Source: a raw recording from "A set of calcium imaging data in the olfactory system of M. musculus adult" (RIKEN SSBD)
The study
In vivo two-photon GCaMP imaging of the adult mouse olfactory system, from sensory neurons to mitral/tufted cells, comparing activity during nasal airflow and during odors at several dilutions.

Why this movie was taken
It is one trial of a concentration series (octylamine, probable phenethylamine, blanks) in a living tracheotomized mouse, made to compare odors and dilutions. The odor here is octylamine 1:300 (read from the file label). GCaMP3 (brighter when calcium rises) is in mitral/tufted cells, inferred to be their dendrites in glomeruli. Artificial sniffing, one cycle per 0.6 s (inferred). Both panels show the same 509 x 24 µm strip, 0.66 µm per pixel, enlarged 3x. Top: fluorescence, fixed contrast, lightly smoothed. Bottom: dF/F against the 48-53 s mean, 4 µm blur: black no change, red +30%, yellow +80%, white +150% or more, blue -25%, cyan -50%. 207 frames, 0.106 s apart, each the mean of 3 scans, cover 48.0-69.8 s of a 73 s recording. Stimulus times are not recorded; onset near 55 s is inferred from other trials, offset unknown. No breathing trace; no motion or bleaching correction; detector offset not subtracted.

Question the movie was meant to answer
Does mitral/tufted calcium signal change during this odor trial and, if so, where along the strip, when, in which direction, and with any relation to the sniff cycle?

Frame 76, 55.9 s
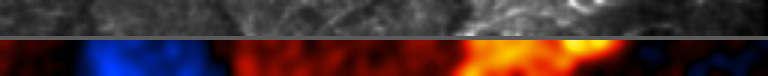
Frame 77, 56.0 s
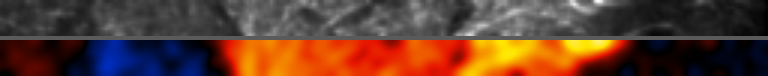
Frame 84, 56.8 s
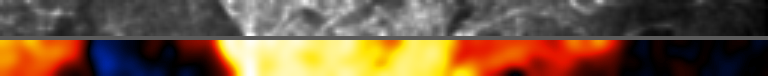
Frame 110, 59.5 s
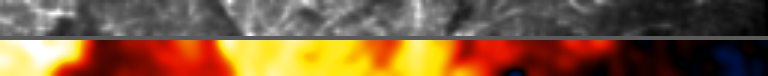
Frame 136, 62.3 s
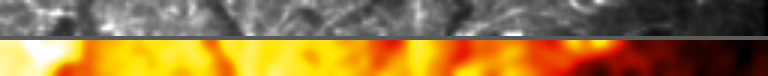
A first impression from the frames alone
One glomerulus fires at the start and end of the odor but is weak in between, with the end burst growing from sniff to sniff. Seen: mitral/tufted peaks run about +76, +58, +41% at 55.5, 56.1 and 56.7 s, stay at +15-35% during the plateau, then return as +48% and +75% at 61.5 and 62.1 s before collapsing by about 63 s. The first sequence falls and the second rises, roughly a mirror image in time. Inference: the glomerulus may respond best to an intermediate odor level, crossed once as octylamine rises and again as it clears. Very sensitive sensory axons going into depolarization block, or feed-forward inhibition that grows with concentration, could do this. A tuft with lasting receptor adaptation should not recover in one or two sniffs at offset. Release from lateral inhibition is the main alternative. Onset and offset times are themselves inferred.

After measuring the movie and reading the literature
Odor-sensing unit peaks as strong odor starts, clears
In one trial in one mouse, a processing unit in the smell center responded strongly to a strong amine odor as it began and apparently as it ended but weakly in between, whereas a threefold weaker dose kept it active throughout, as if it responds best to a middle odor level.

What is missing comes first: the 1:300 trial has no repeat, there is no other octylamine dilution besides 1:900, odor duration is fixed, and no odor, valve or receptor-neuron signal exists. Everything below concerns one glomerulus in one mouse.

Seen. During octylamine 1:300 this glomerulus responds first, fades over about four sniffs, stays weakly sniff-driven, and fires again as the odor apparently ends. Sniff peaks run +140, +111, +79 and +58%, hold at 51-66%, then reach +81% and +129% before collapsing. The second event is 2.3 times the last plateau peaks. It fills the same neuropil as the first (r = 0.90; 30 of 30 active blocks). A scan of all five movies finds an event of this size only here. Motion, saturation, averaging and spill-over do not account for it, though spill-over may inflate the plateau. The growth is two sniffs only, and the first overlaps a strip-end transient also present in the other movies.

The comparison the first reader requested is available once. At threefold dilution the same glomerulus is sustained at 134-165% after its early peak and declines without a burst. The strong-odor burst returns to about that plateau (block means 1.09 and 1.09), though not to the weak dose's early 229%. Both Pna trials adapt with no burst, and the blank is flat. Adaptation alone does not explain the notch.

Inferred. The simplest account is that net output peaks at an intermediate octylamine level, crossed while odor builds and again while it clears (about 65%). What bends the curve is untested. The large neighbor mirrors the target (r = -0.82 at 1:300), and at equal neighbor activity the target is about equal at both doses, so release from its inhibition is a strong rival. Within the strong-odor plateau the relation is positive (r = +0.56), which does not help that rival, and two other active neighbors stay high during the burst. The first-sniff decline, which seemed to precede the neighbor, is small once frames are matched. Depolarization block and local inhibition remain possible, without direct evidence.

Known. Non-monotonic mitral/tufted glomeruli are common (PMC11908152), as are reports of OFF and concentration-change cells (PMC3578271; PMC6397952). What may be new is the second crossing within one trial. The probable source paper and Lecoq 2009 were not readable. Next test: repeated dilutions and varied duration with a photoionization detector, imaging receptor axons.

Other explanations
These are possible causes of the falling limb, or alternatives to it; they overlap.
1. Lateral inhibition from the large neighbor (columns 250-440), released as it declines: about 35%. For: sniff-mean target and neighbor are inversely related at 1:300 (r = -0.82; -0.74 without the first sniff); at the burst target 0.99 with neighbor 1.18, and in the 1:900 plateau 1.12-1.18 with neighbor 1.16-1.25, so equal neighbor activity goes with about equal target. Neighbor rise (56.04 s) coincides with the cut second sniff. Against: within the 1:300 plateau r = +0.56; both cells also follow odor level, so correlation does not show cause. The left (276-291%) and second (111-136%) glomeruli stay high during the burst, so those two are not the releasing source.
2. Sensory-axon depolarization block: about 20%; no receptor-neuron signal here.
3. Feed-forward intraglomerular or presynaptic inhibition: about 20%; not separable from 2 here.
4. Receptor adaptation alone: 5%. It is present (Pna peaks fall from 173-176% to 63-91%) but does not predict a 2.3-fold rise.
5. Offset-tuned or rebound cells within the same tuft: 10%; r = 0.90 with the onset map does not exclude them.
6. Valve or flow pulse: 5%. May add to the 61.55 s peak; the larger peak is 0.74 s later and the transient brings no burst in the other 3 odor trials.
7. Motion, bleed-through or processing: below 5%. The three-scan averaging (0.106 s frames) and smoothing can blunt sniff peaks and shift timing by about a frame, but cannot make a two-sniff event of this size in one trial and not in four processed identically. The 48.0-69.8 s excerpt includes the whole event and its baseline. Focus change along depth is not measured, but neighbors do not change together with the burst.

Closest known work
Nearest opened: PMC11908152 (passages read). Mitral/tufted glomeruli, GCaMP6f, awake mice; nearly half have increasing-then-decreasing concentration responses, most in sensitive glomeruli, attributed to inter- and intraglomerular inhibition. Same: non-monotonic dose response in mitral/tufted glomeruli. Left as new: in one trial, a second peak at apparent odor clearance that vanishes at threefold dilution; the passages read do not describe it.
PMC6397952 (opened): mitral/tufted cells selective for concentration increments or decrements. Differs: direction-selective spiking; here the same tuft area is active both times.
PMC3578271 (opened): juxtaglomerular OFF responses; 2% of glomerular regions OFF. Differs: separate OFF units.
PMC4219419 (opened): mitral cells occasionally off, no off responses in almost 1000 tufted-cell pairs.
PMC7198493 (opened): depolarization-induced silencing of receptor neurons, drastic in OMP-knockout mice. Possible mechanism only.
PMC8059884 (opened): concentration-dependent glutamate input dynamics.
PMC9352350 (opened): amines activate putative TAAR glomeruli.
PMC9925048 (opened): locust receptor-neuron offset motifs.
PMC12236928 (opened): strong odor suppresses other glomeruli's cells within tens of ms.
PMC6666444 (Lecoq 2009, peripheral adaptation at high odor): not in the open collection, important unread lead.

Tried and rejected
Motion: in-plane registration over columns 470-620 found at most 0.4 px at 1:300, 0.6 px in any movie. Saturation and duplicated frames: rejected. Bleed-through: neighbor dF/F falls as the burst rises, and subtraction leaves both peaks. Different area in the burst: rejected for most of the region, r = 0.90; a bright spot near column 515, rows 28-36, and a patch near column 640 rise late and persist, so they were left out. Blank: maximum +16%. Deconvolution with assumed decays keeps both shapes (0.4 s: 3.7, 1.72, 0.97 ... 1.49, 2.78 at 1:300; 2.69, 4.87, 3.51 then mostly 2-3 at 1:900). First-sniff decline as evidence against lateral inhibition: withdrawn after checking frame lags. Sniff-phase shifts: computed, too little data to use. Literature searches ran out.

